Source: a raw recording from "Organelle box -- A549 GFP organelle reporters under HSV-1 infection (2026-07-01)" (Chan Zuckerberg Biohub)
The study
Live A549 human lung adenocarcinoma cells, each well carrying one GFP-tagged organelle marker, are filmed uninfected or with mCherry-tagged herpes simplex virus 1 (HSV-1) at MOI 3, on a spinning-disk confocal.

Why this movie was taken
It is one of 16 infected fields for this marker (9 uninfected fields, well A6, are the controls), in a collection following different organelle markers during infection. Nobody chose it for what it shows; it may be uneventful. Fields of one well may overlap. Top left: GFP-CLTA (clathrin-coated vesicles), a maximum projection that may not span the cells' whole depth. Top right: label-free phase reconstructed from brightfield, one plane. Bottom left: viral mCherry, which fills infected cells, one plane. Bottom right: Hoechst (DNA), one plane. Seven frames, at 0, 3, 6, 9, 12, 15 and 18 h after virus was added; 0.351 µm per pixel. Cells can move, divide or detach unseen between frames. Fluorescence is shown at gamma 0.7 with fixed contrast; the brightest parts can saturate. Bleaching, drift and focus are uncorrected.

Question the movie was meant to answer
Do the CLTA signal, cell shape, viral mCherry and DNA stain change over 18 h after virus addition, and if so when, in which cells, and how does this compare with uninfected fields?

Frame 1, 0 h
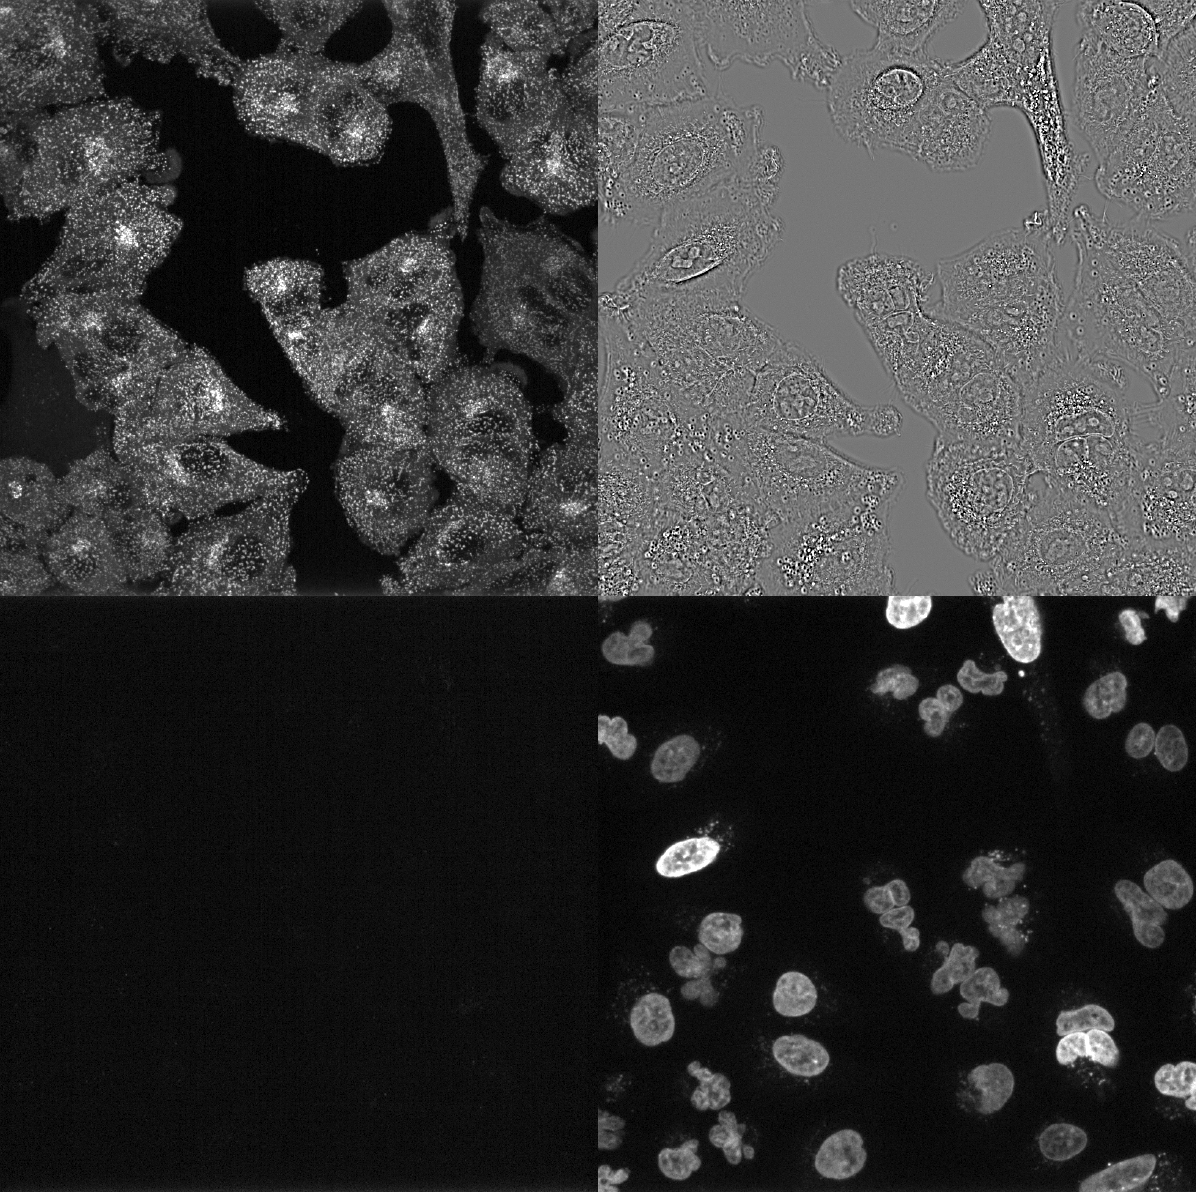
These A549 lung epithelial cells carry GFP on clathrin light chain A, a subunit of the triskelions that assemble into coats on budding membranes. Coats at the plasma membrane take up receptors and shed within minutes, whereas coats at the trans-Golgi network and endosomes sort cargo such as lysosomal enzymes. Both pools appear to be present here: discrete GFP-CLTA puncta are scattered to the edges of most cells, and a dense cluster sits beside many nuclei, probably the trans-Golgi and recycling endosomes. GFP level varies from cell to cell, and one cell at the left edge is almost unlabelled.

HSV-1 delivers its genome to the nucleus, expresses genes in successive waves, replicates DNA there and acquires its final envelope on trans-Golgi or endosomal membranes, so infection could disturb the juxtanuclear pool. Viral mCherry is at background, as expected before viral gene expression, so infected cells cannot yet be identified.

The cells are flat and attached in islands, with open substrate between them. Many nuclei are already lobed or apparently fragmented and a few stain strongly with Hoechst; this variation precedes any visible infection and must not later be credited to virus. Faint Hoechst specks near some nuclei may be dye in lysosomes or mitochondrial DNA.

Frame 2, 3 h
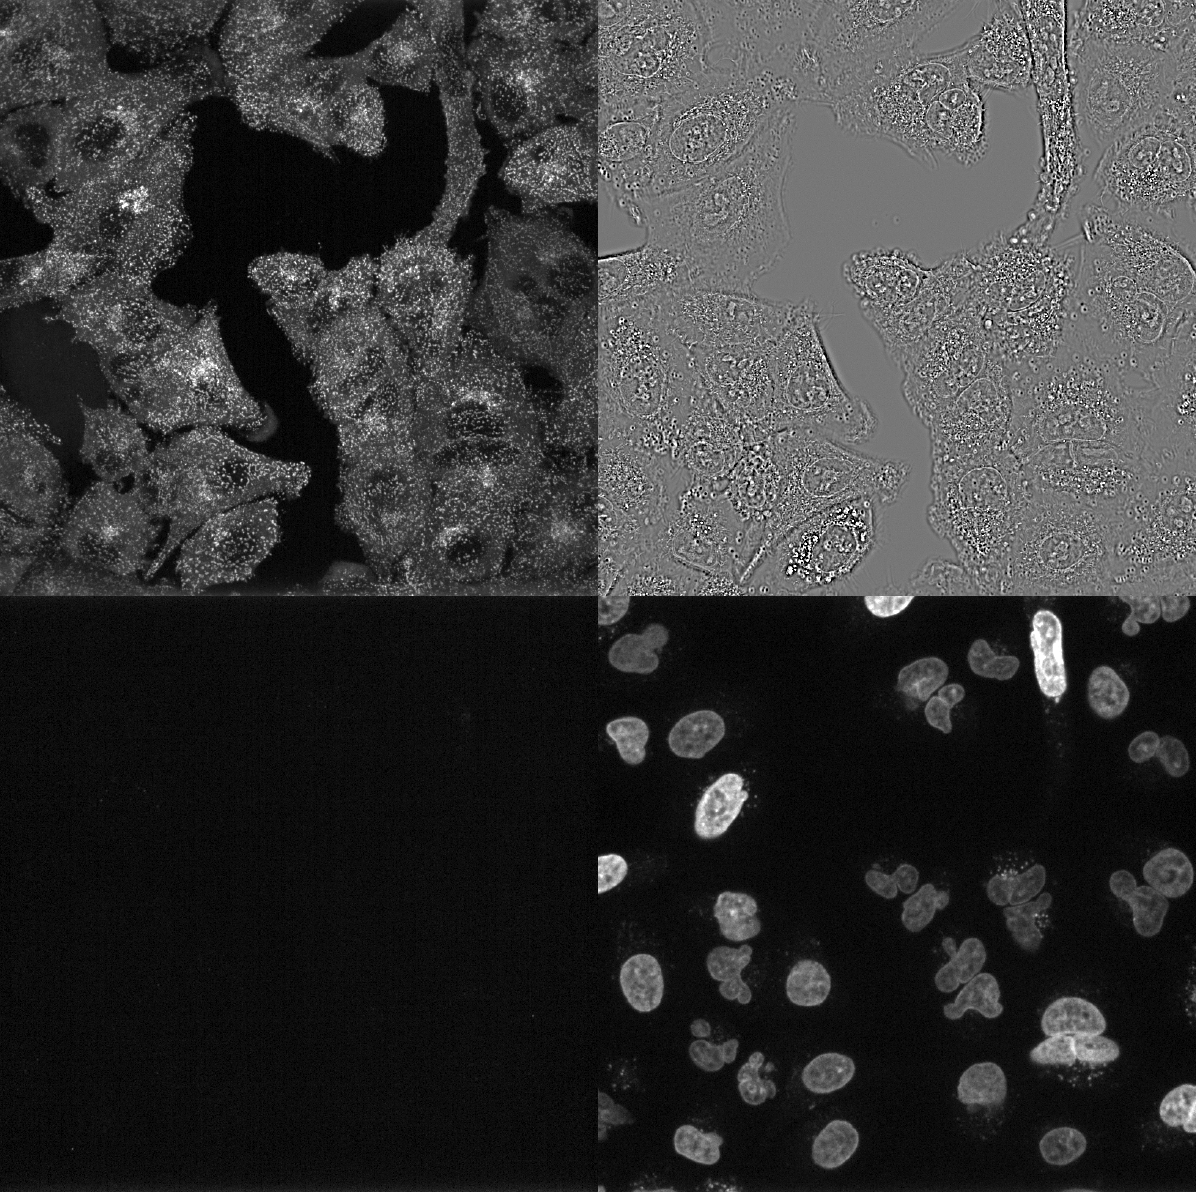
The cells are still moving and spreading, with no detectable viral expression: mCherry remains at background. HSV-1 immediate-early genes are commonly active by 3 h in other work, so this doesn't rule out infection; the reporter may come on later or still be maturing. Cell cover rises from about 75% to 80% of the field, as it does in uninfected fields over the same interval, so spreading itself is still normal behaviour.

GFP-CLTA still marks puncta throughout most cells, but strongly enriched juxtanuclear clusters fall from about 22 to 10. Coats may be redistributing between the trans-Golgi/endosomal pool and smaller peripheral structures. Uninfected fields keep their cluster number over these 3 h, but two other infected fields also lose few or none, so this early fall may be local variation or focus rather than a consistent viral effect.

The left-hand cells have broadened, and the elongated upper cell has pushed against the central island. Several lobed nuclei have smoother, better-defined outlines, and the tight group of three at lower right covers more area. Spreading probably flattens the nuclei, though focus may contribute. Their persistence in attached cells argues against reading the earlier "fragmented" shapes as apoptosis.

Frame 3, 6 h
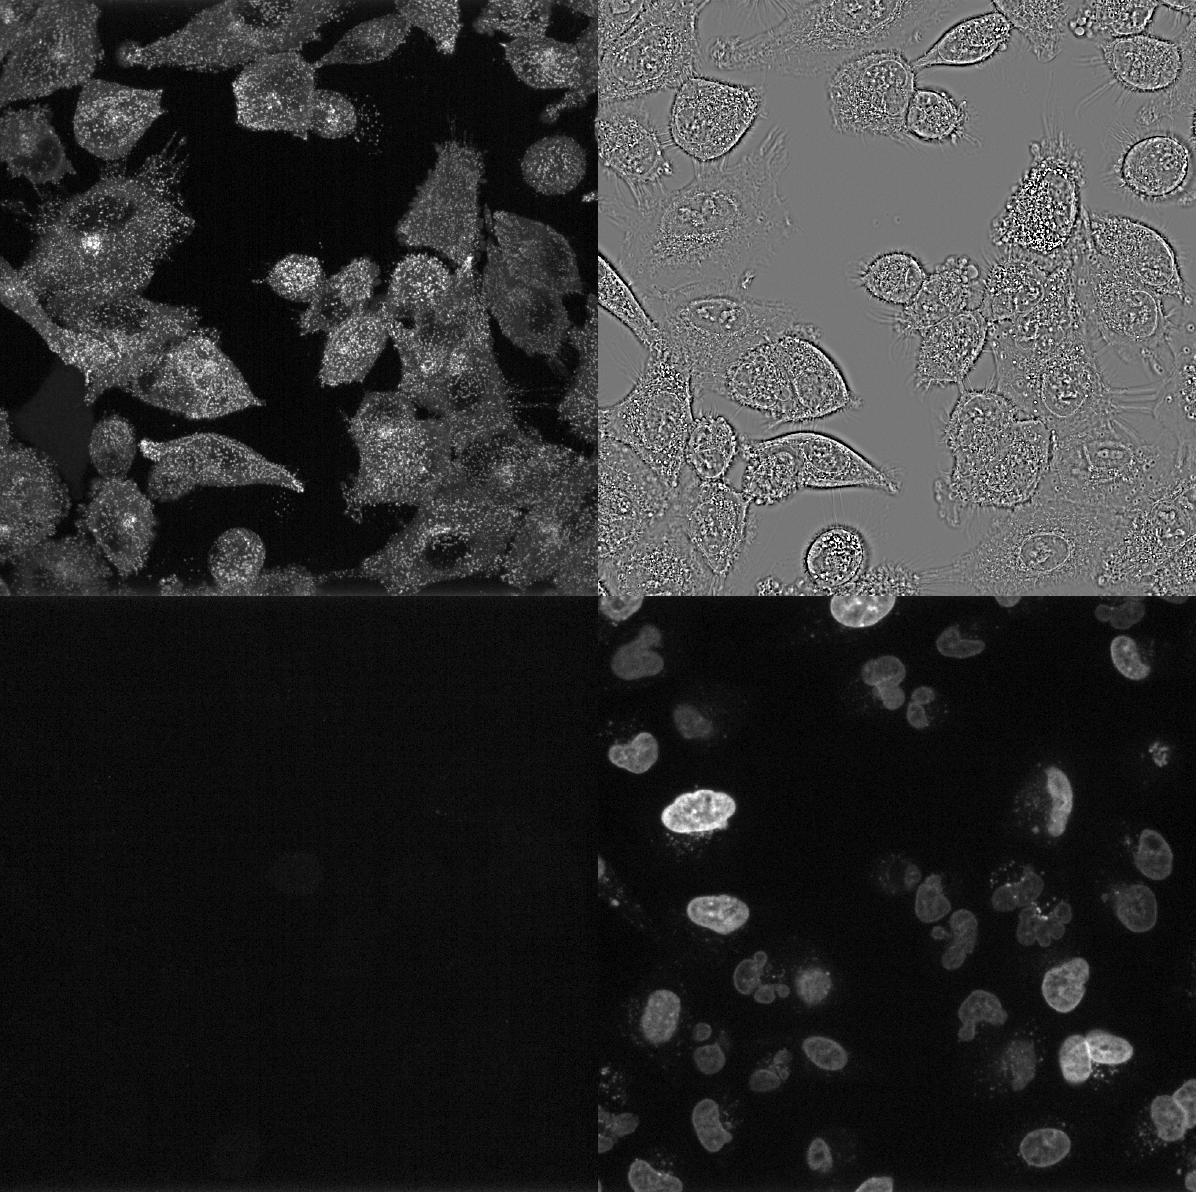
Many cells have stopped spreading and are now contracting, and the islands are breaking up: cell cover falls from about 80% to 63% of the field. Several cells have rounded or narrowed to spindles, leaving fine retraction fibres and wider gaps, while others, such as the broad left-hand cell, stay flat. Two other infected fields contract likewise, whereas three uninfected fields keep spreading, so ordinary motility doesn't explain it. HSV-1 cytoskeletal and adhesion remodelling is the likely cause, although each condition comes from one well.

Viral mCherry is just above background in two rounded cells, one at the central island's edge and one near the bottom. Other rounded cells stay at background, so thickness doesn't explain it. The still-spread right-hand cell may be rising more weakly, so contraction doesn't track the reporter. One of its nuclei has a Hoechst-poor pocket, perhaps an early replication compartment or a nucleolus.

GFP-CLTA remains punctate, and the left-hand cell keeps its compact juxtanuclear cluster. A rounding cell at the top leaves a field of GFP-CLTA puncta on the vacated substrate. Several nuclei look smaller or blurred, as expected when rounding lifts them from focus.

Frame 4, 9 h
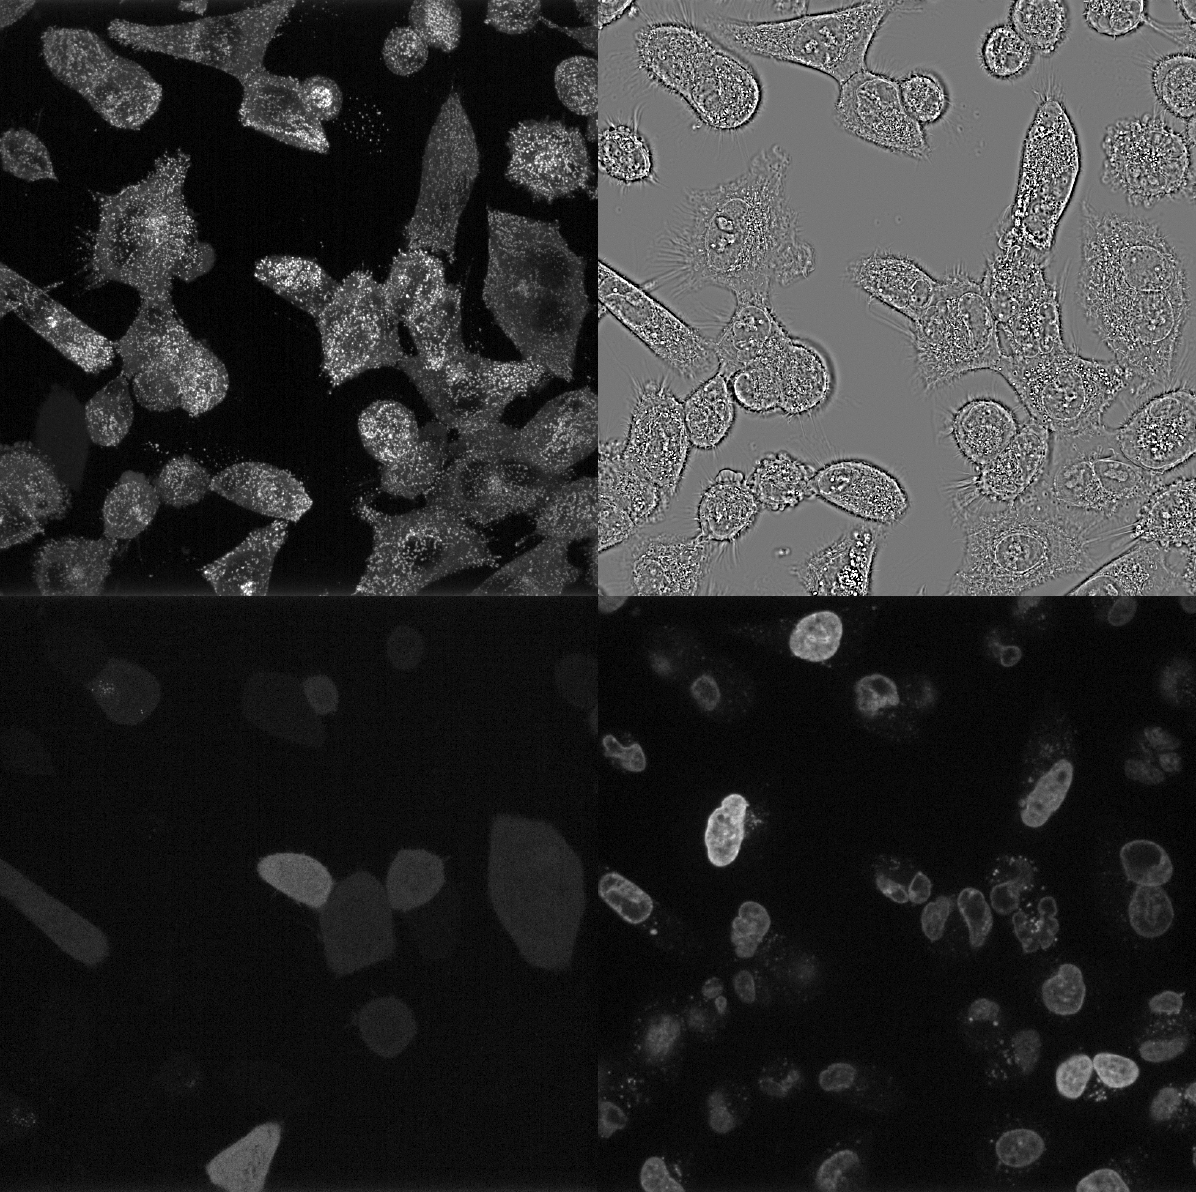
Viral gene expression is now unmistakable but uneven: about 17 cells contain mCherry, several only just above background. The brightest are the now-elongated cell at the central island's edge and a triangular cell near the bottom, the two faint candidates at 6 h, so that signal was real reporter expression. The spread probably reflects differing genome doses and onset times. The lower cell of the upper-left pair already contains a small group of mCherry specks.

Chromatin is reorganising in some expressing cells. In the large right-hand cell, the Hoechst-poor pocket seen in one nucleus at 6 h has become a large void with a bright rim, its second nucleus changing less; the left-edge spindle's nucleus is also rimmed. Such nuclei are rarer in uninfected fields. HSV-1 replication compartments expand and push chromatin outward over roughly these hours in other work (PMC6832731), a likely cause here, though focus can contribute.

Contraction continues but still doesn't track mCherry: the right-hand expressing cell stays flat, while several rounded lower-left cells show little or none. Strong juxtanuclear GFP-CLTA clusters are fewer than in uninfected fields. The mCherry-negative left-hand cell has lost its compact cluster, whereas the bright triangular cell has one, so dispersal doesn't follow reporter level.

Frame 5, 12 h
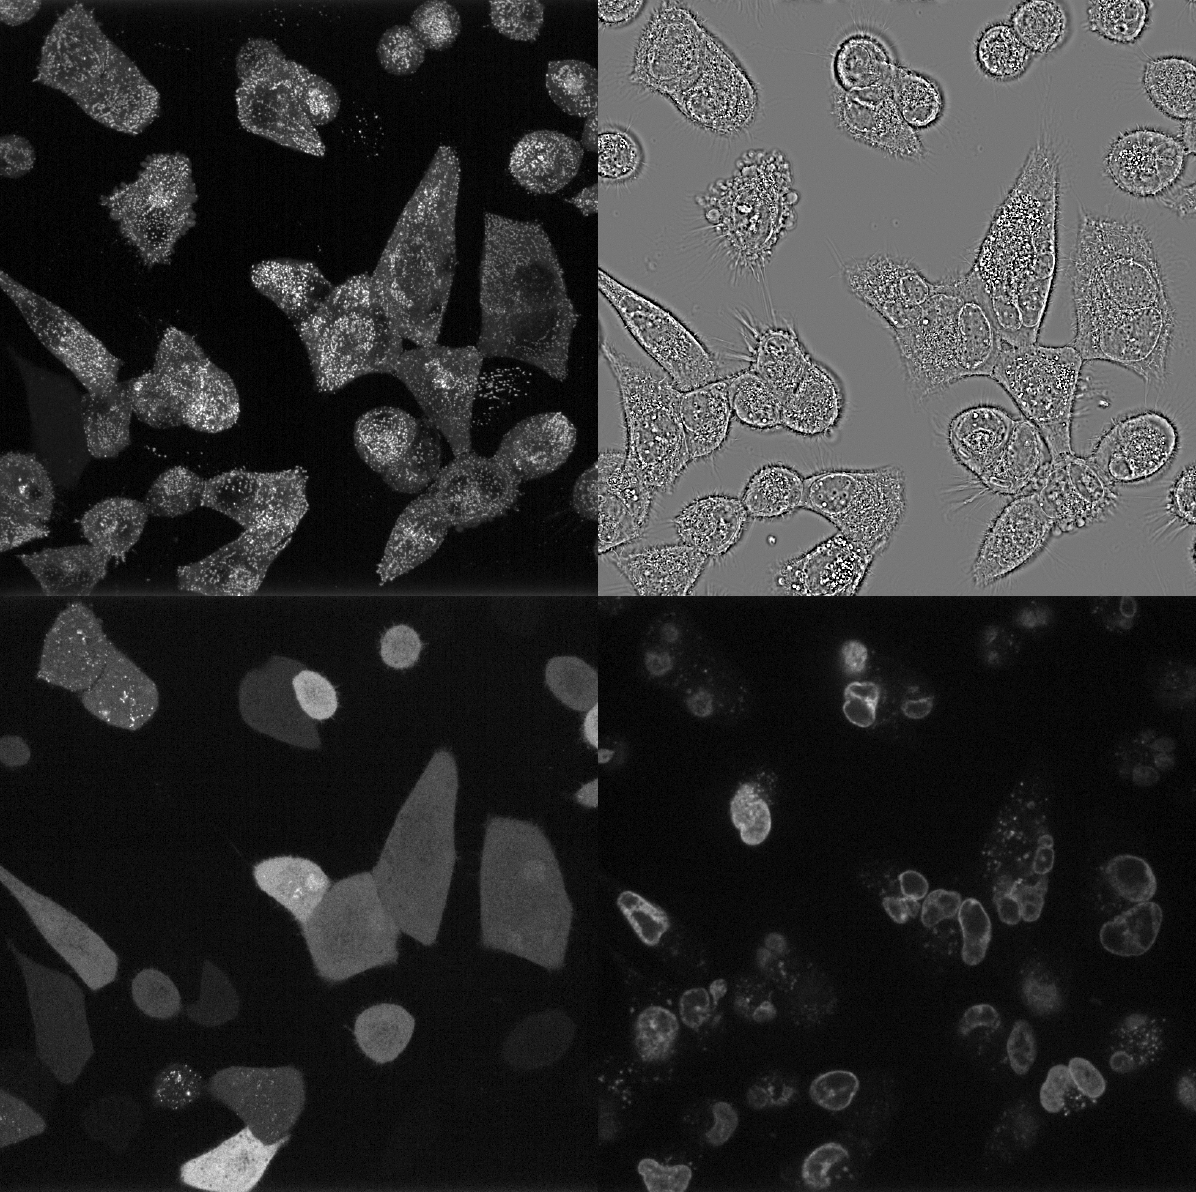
Viral expression is both intensifying and spreading through the population. mCherry has risen in most cells already expressing it and is now clear in others, including the lower-left cell with almost no GFP. New positives may be late starters from the original inoculum; secondary spread cannot be excluded. mCherry specks in both upper-left cells and a small round cell could be viral assemblies or lysosomal material.

Hoechst-bright rims with dimmer interiors now mark more expressing nuclei, including both bottom neighbours, while several mCherry-negative nuclei remain evenly stained. In the right-hand cell and the island-edge cell, mCherry is about 1.4 to 1.5 times the cell median inside such a cleared nucleus, suggesting viral protein gathering in a replication compartment.

The mCherry-negative left-hand cell has shrunk and blebbed, whereas an expressing bottom cell has flattened. The mCherry-negative spindle above the island, with its single large nucleus, is no longer recognisable there; it probably detached or moved. An expressing island cell, identifiable by lobed nuclei and Hoechst specks, has extended into the space. The mCherry-negative cell below the island withdrew its side arm, leaving GFP-CLTA puncta along fine fibres: adhesive clathrin structures, or membrane remnants. Strong juxtanuclear clusters remain scarce, though that cell keeps one.

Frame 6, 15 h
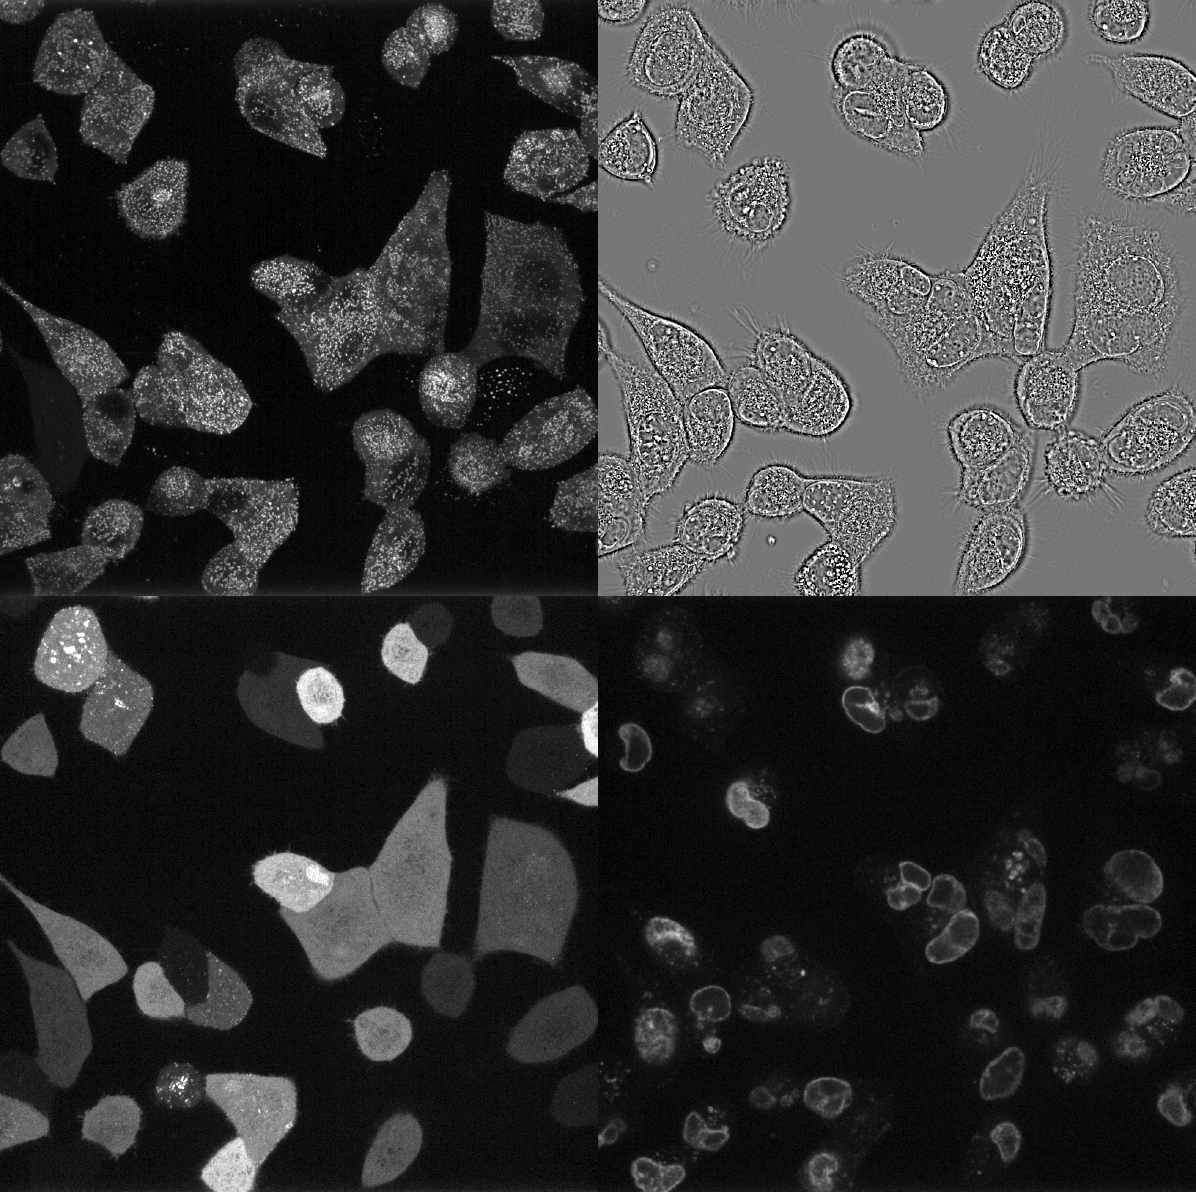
Viral expression is still recruiting cells. The previously mCherry-negative cell below the central island has rounded and now expresses faintly, so its earlier contraction preceded detectable reporter. Several other cells, including the lower spindle, have also become clearly positive; late onset or secondary spread could explain this.

mCherry remains concentrated at distinct sites. One of the upper-left pair has rounded and its specks have grown into large, bright bodies, probably protein aggregates, lysosomal material or viral assemblies. In the bright cell at the central island's edge, the mCherry patch inside a Hoechst-rimmed nucleus has enlarged since 12 h, while the right-hand cell's nuclear enrichment has weakened. This fits viral protein moving into and out of replication compartments, although one plane cannot exclude focus.

GFP-CLTA puncta are evenly scattered in several expressing cells, including the bottom neighbours, without a measurable change in punctum size. Strong juxtanuclear clusters stay scarce here while uninfected fields keep theirs. The mCherry-negative left-hand cell has resorbed most of its blebs and regained a compact cluster, so neither its blebbing nor its cluster loss was terminal. Many GFP-CLTA puncta below the island sit exactly where they were at 12 h, unlike endocytic coats that shed within minutes.

